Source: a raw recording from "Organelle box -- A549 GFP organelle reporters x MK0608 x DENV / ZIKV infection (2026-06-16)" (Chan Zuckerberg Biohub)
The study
Live human A549 lung adenocarcinoma cells, each well carrying one GFP organelle marker and one mCherry virus reporter, were filmed in 3D with or without virus, and with MK-0608 (a chemical inhibitor of viral genome replication) or its solvent DMSO. With this marker there are four conditions: uninfected or dengue virus, each with DMSO or drug.

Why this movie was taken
It is one of 16 fields of the dengue plus 30 uM MK-0608 well (D2), part of a systematic collection and not chosen for an event. Top left: GFP-TOMM20, mitochondrial outer membrane (maximum projection, perhaps not the whole cell depth). Top right: label-free phase, one plane. Bottom left: mCherry pAL40, dengue sensor; from general knowledge, not the record, such sensors are anchored in the endoplasmic reticulum and move to the nucleus when cut by viral protease. Bottom right: merge, GFP green, mCherry magenta. Spinning-disk confocal, 0.353 µm per pixel, gamma 0.7, fixed contrast; bright parts can saturate. Four frames, 0, 6, 12 and 18 h after the first, which came a few hours after virus was added (exact time and dose not given). Cells can move, divide or detach unseen between frames; drift, bleaching and focus are uncorrected.

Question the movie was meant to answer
With virus and drug both present, do sensor location, mitochondria or cell number and shape change over 18 h, and if so, when and in which cells?

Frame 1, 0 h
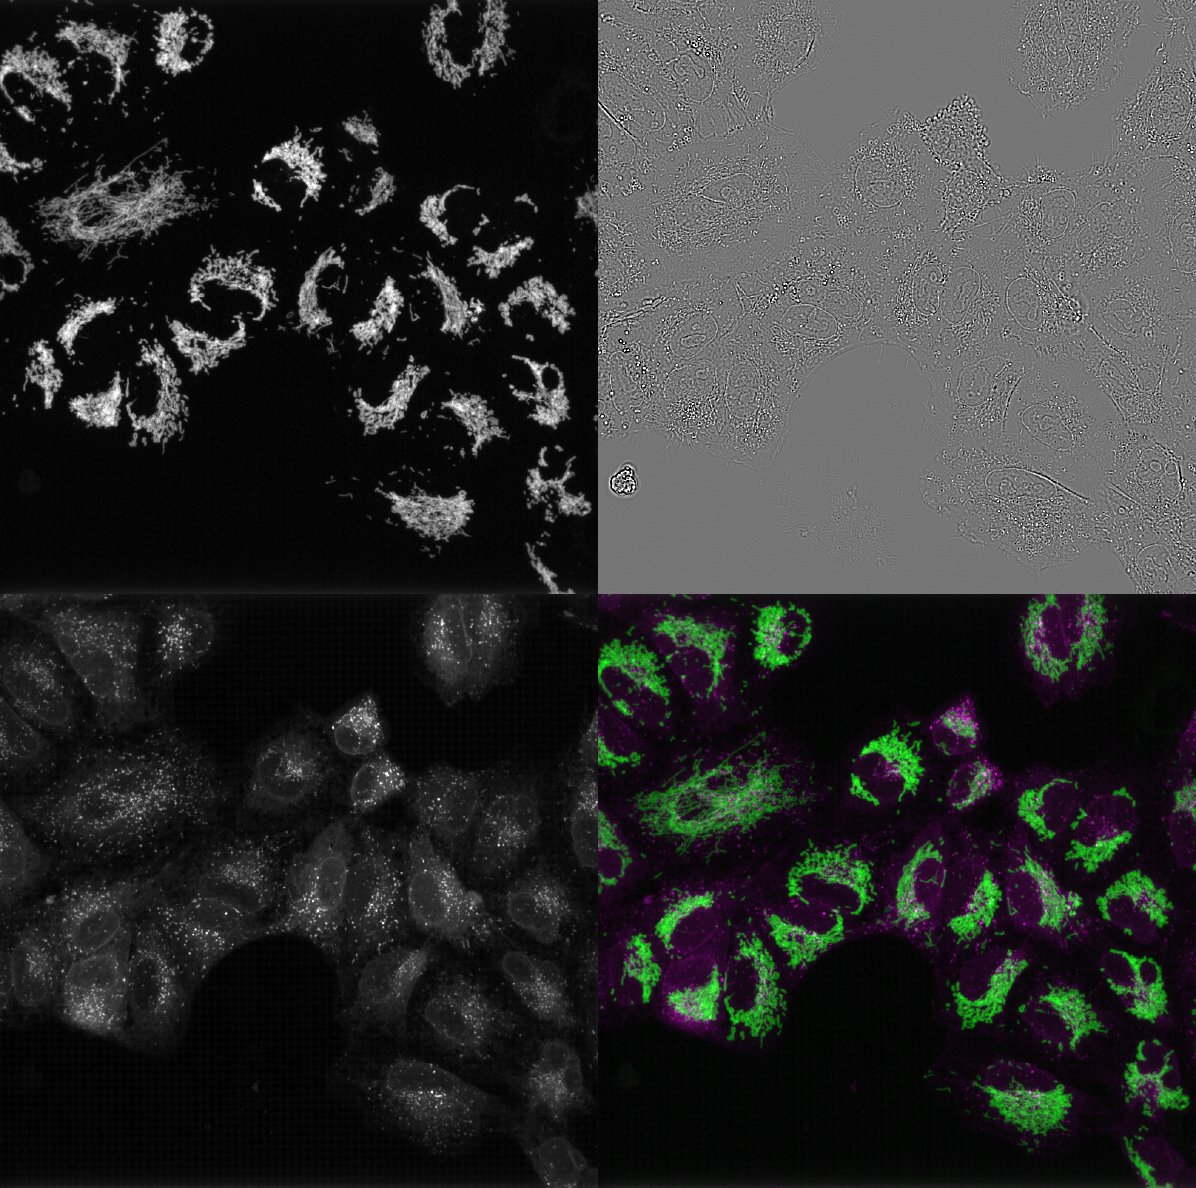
These A549 cells are lung epithelial cells that dengue virus can infect. After endocytosis the virus delivers its RNA to the cytoplasm, and the ER translates it into a polyprotein that the viral protease helps cut. That protease should also release the sensor from the ER and let it enter the nucleus. MK-0608, a nucleoside analogue, blocks viral RNA copying rather than entry, so incoming genomes may still be translated, but protease should stay scarce if the drug works. What TOMM20 should show is less certain: dengue is reported to elongate mitochondria, but in A549 cells its protease is reported to cut mitofusins and impair fusion, which shortens them [PMC4696832].

No cell yet shows clear sensor translocation. The sensor is hazy and punctate in the cytoplasm, outlines several nuclei as expected for the ER-continuous envelope, and leaves nuclear interiors without a strong signal; the puncta may be mCherry held in lysosomes. Roughly 30 mostly flat, attached cells form a subconfluent sheet around open gaps. Most gather short, tubular mitochondria in a crescent beside the nucleus, while one large, spread cell with two nuclei carries long filaments, so cells already differ at baseline. At least one well-spread cell carries almost no TOMM20 or sensor, so its infection could not be reported at all. Two small adjacent cells have brighter sensor and weaker TOMM20; they could be recent daughters or stressed cells. A refractile, round body lacking TOMM20 is probably a dead cell. Infection status cannot be read from this frame.

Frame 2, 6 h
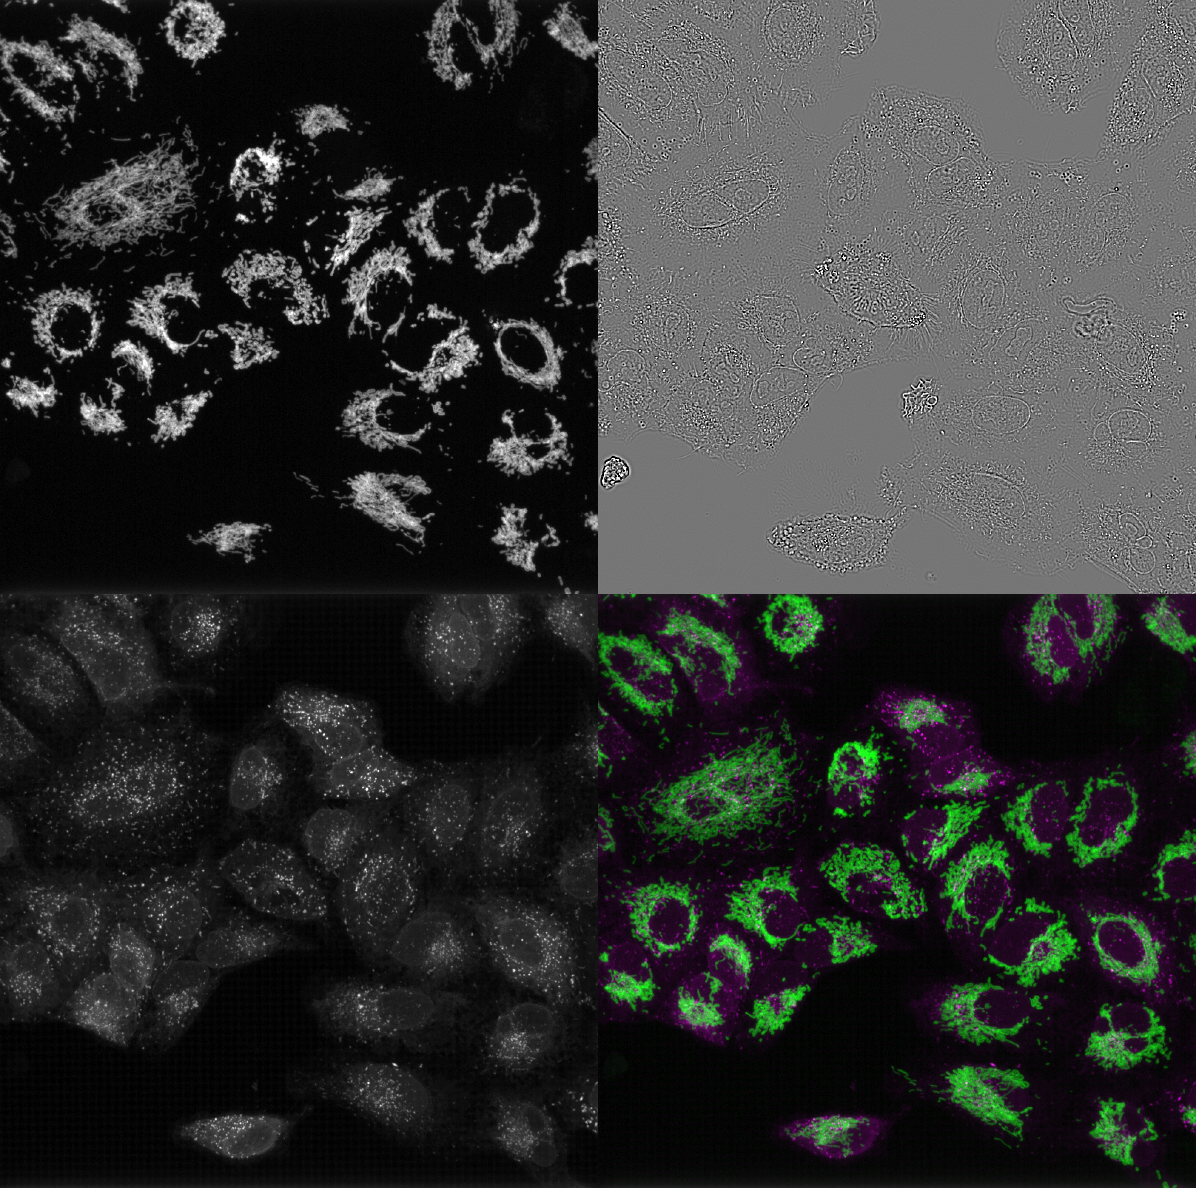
The cells keep moving and remodelling, but the sensor still gives no clear sign of viral protease activity. mCherry remains punctate and hazy in the cytoplasm, and the faint signal over some nuclei, no stronger than the surrounding cytoplasm in most cells, could come from ER above or below them in a projection. In another dengue sensor line, translocation began about 8 h after infection [PMC9640912], so silence here need not mean absence of virus. In two infected fields without drug, however, a number of nuclei have already filled at this time point, so MK-0608 probably delays the response.

The two small, sensor-bright cells have flattened and enlarged while staying neighbours. Their re-spreading favours recent daughters over dying cells, though no division was seen. A central cell has lost its nuclear outline and spreads sensor through the whole cell, with mitochondria pushed aside from the middle; it is probably entering mitosis, so its sensor location says nothing about protease. One elongated, sensor-bright cell now occupies the lower gap. It may have migrated there, or settled from above, since an out-of-focus object lay over that spot at 0 h.

Several cells now carry mitochondria in fuller rings around the nucleus, probably through transport and shape change. The large spread cell keeps its long filaments, and no field-wide elongation follows. Cell number stays roughly similar, with a few refractile clumps lacking TOMM20, probably debris; their source is unseen.

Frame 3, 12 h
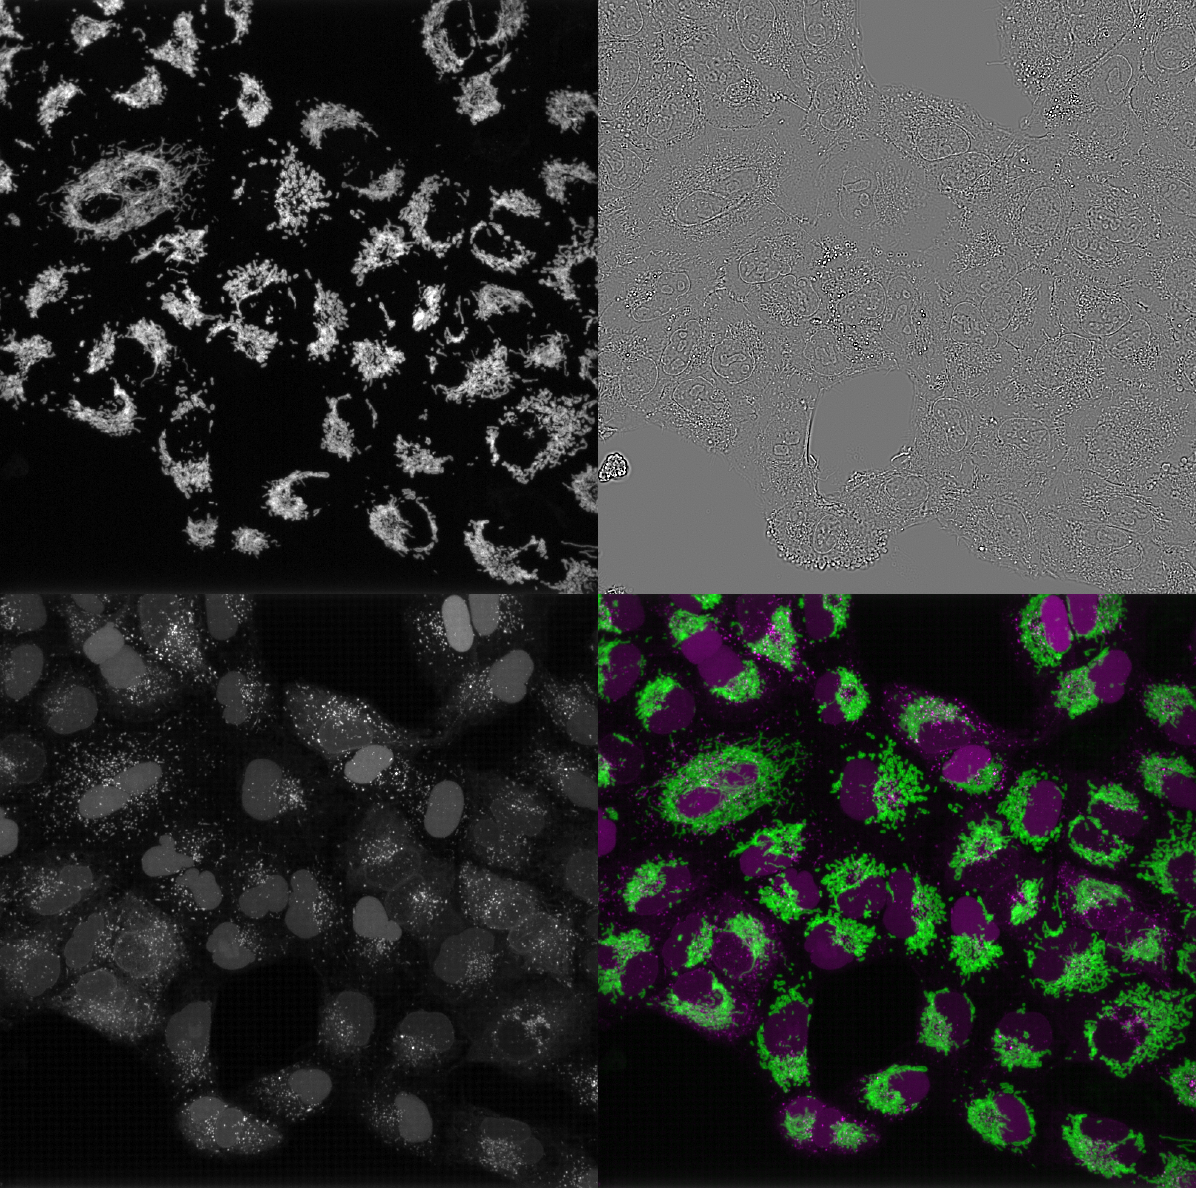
The dengue sensor has now entered the nucleus in most cells: mCherry fills smooth nuclear ovals that were dark or only hazy at 6 h. This suggests viral protease has cut it from its ER anchor, so infection got past entry and translation despite MK-0608. Drug-independent leakage is an unlikely explanation, because the sensor stays mainly cytoplasmic at this time in uninfected fields with or without the drug. Either incoming genomes made enough protease or replication was incompletely blocked.

The response is uneven. Sensor is clearly concentrated in about 60% of nuclei, while about a third of cells show little or no enrichment, including adjacent cells in the centre and at the lower left. Of the two sensor-bright neighbours, one has a strongly filled nucleus while the other stays mostly cytoplasmic. Differences in viral dose or timing could explain this.

Mitochondria remain mostly short tubules, with no clear field-wide fragmentation or elongation, so mitochondrial remodelling does not accompany the sensor response. The large cell keeps its filaments around its two nuclei, both now sensor-filled. Several filled nuclei are indented or lobed, a shape that a few cells already had at 0 h.

Cell number rises to roughly 50, through division or immigration, and the sheet fills gaps without widespread rounding, so cells tolerate this stage.

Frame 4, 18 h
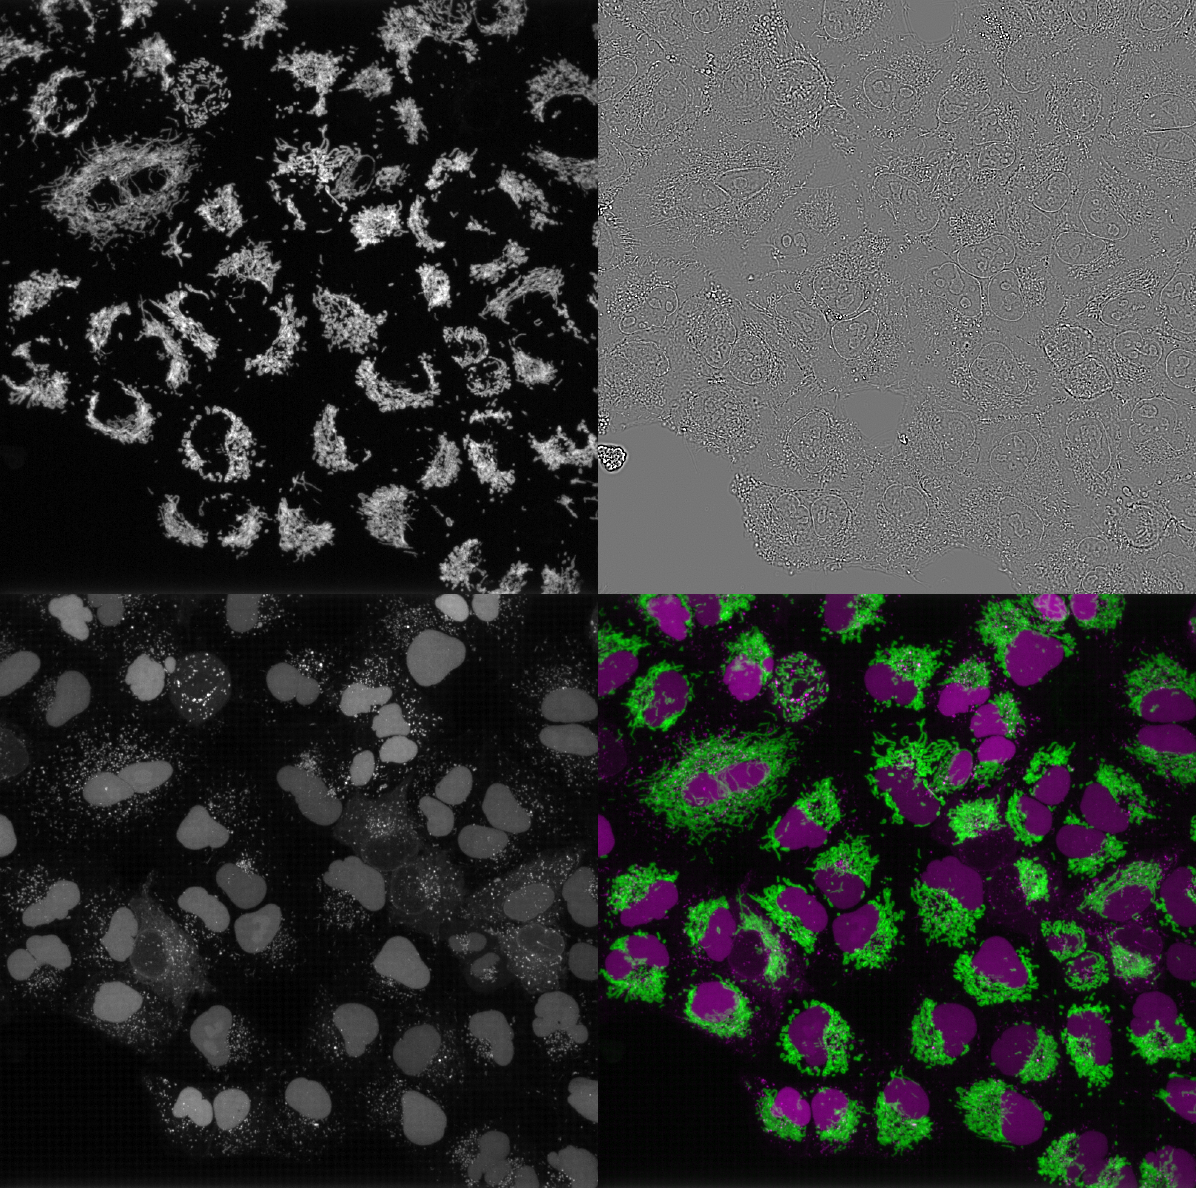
The sensor is now nuclear in nearly every cell: nuclear ovals are almost twice as bright as at 12 h and cytoplasmic haze is weaker, so the cut pool has kept growing. Protease is probably still acting despite MK-0608, since uninfected cells, with or without the drug, still hold the sensor mainly outside the nucleus at 18 h. A few central, right-hand and lower-left cells keep hazy cytoplasm around dim nuclei, and those in the centre and lower left match cells that had not responded at 12 h, suggesting late or absent infection.

Cells are still dividing. One rounded cell has mitochondria scattered throughout and diffuse sensor without a nuclear oval, as expected in mitosis after envelope breakdown, so its sensor location says nothing about protease. Two small, touching cells look like fresh daughters: diffuse sensor still fills the cytoplasm while their small nuclei hold a weak signal, probably through re-import. Division thus probably contributes to the rise to more than 55 cells and to the closing gaps, with no widespread detachment.

Many nuclei are indented or lobed, often beside the mitochondrial crescent. Flavivirus replication sites can cluster on one side of the nucleus in A549 cells [PMC13288479, Zika and West Nile viruses], where they might press on it. Lobed nuclei also occur in uninfected fields and are common in infected cells without drug, so the shape is neither specific to virus nor dependent on drug. Mitochondria remain mostly short tubules; the large cell keeps its filaments despite nuclear sensor, so mitochondrial shape does not track the sensor response.

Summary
Dengue RNA is translated at the ER, where viral protease should cut the sensor and free it to enter the nucleus. MK-0608 should block genome copying, limiting protease. At 0 and 6 h the sensor stayed hazy and punctate in the cytoplasm, with no clear translocation. By 12 h it was clearly concentrated in about 60% of nuclei, and by 18 h it filled nearly all, with nuclei almost twice as bright and weaker cytoplasmic haze. Viral translation and protease activity therefore probably proceeded despite the drug: uninfected fields, with or without MK-0608, kept the sensor mainly cytoplasmic for 18 h. In infected fields without drug some nuclei had already filled by 6 h, so the drug appears to delay the response rather than prevent it. A few cells kept cytoplasmic sensor at 18 h.

Mitochondria moved between perinuclear crescents and rings but stayed mostly short tubules, without clear fragmentation or elongation; one large binucleate cell kept long filaments throughout. Cell number rose from roughly 30 to about 50 at 12 h and more than 55 at 18 h as cells migrated, spread and probably divided, closing much of the open space. Mitotic-looking cells at 6 and 18 h show that proliferation continued, without widespread rounding or detachment.

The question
The movie, read beside the other conditions, answers most of it. Sensor location clearly changes: the shift appears between 6 and 12 h, involves most cells by 12 h and nearly all by 18 h. About a third of cells still show little nuclear enrichment at 12 h; a few, in the centre, on the right and at the lower left, remain exceptions at 18 h. Mitochondria show no clear change of form and do not track the sensor: the large cell responds with its filaments intact. Cell number rises, most visibly by 12 h, while the sheet fills gaps; nuclei look lobed in several cells by 12 h and in many by 18 h. Comparison with uninfected fields ties the sensor shift to virus rather than drug, and comparison with infected fields without drug suggests a delay of several hours. With one well per condition and 6 h steps, the size of that delay is uncertain. The sensor reports protease, so it does not show how far genome copying was reduced.

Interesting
First, many sensor-filled nuclei are indented or lobed, often beside the mitochondrial crescent. Viral factories or swollen ER could press on them, but a few nuclei are lobed at 0 h and others in uninfected fields, so crowding or A549 variability contributes. The same shapes are common in infected cells without drug, so MK-0608 is not needed. The shape is clear, the cause uncertain. Stain the lamina, ER and double-stranded RNA in all four conditions.

Second, several weak responders lie close together at 12 and 18 h, beside strong ones. They could be siblings that escaped infection, later infections or protected neighbours. Similar weak pairs occur in infected cells without drug, so the drug alone need not explain them. I am confident of the uneven response, but not that the clustering exceeds chance. Track lineages at shorter intervals, then stain viral protein and interferon-response markers in the same cells.

Third, the large spread cell has two nuclei from the start, both filling with sensor by 12 h, and keeps long mitochondria. It may be a cell that failed cytokinesis, or a polyploid or senescent cell with a distinct fusion balance. A similar large cell with long filaments occurs in an uninfected field, so infection is not required for this state. Confidence is high for two nuclei and persistence, low for cause. Test with DNA content, senescence markers and DRP1 phosphorylation.

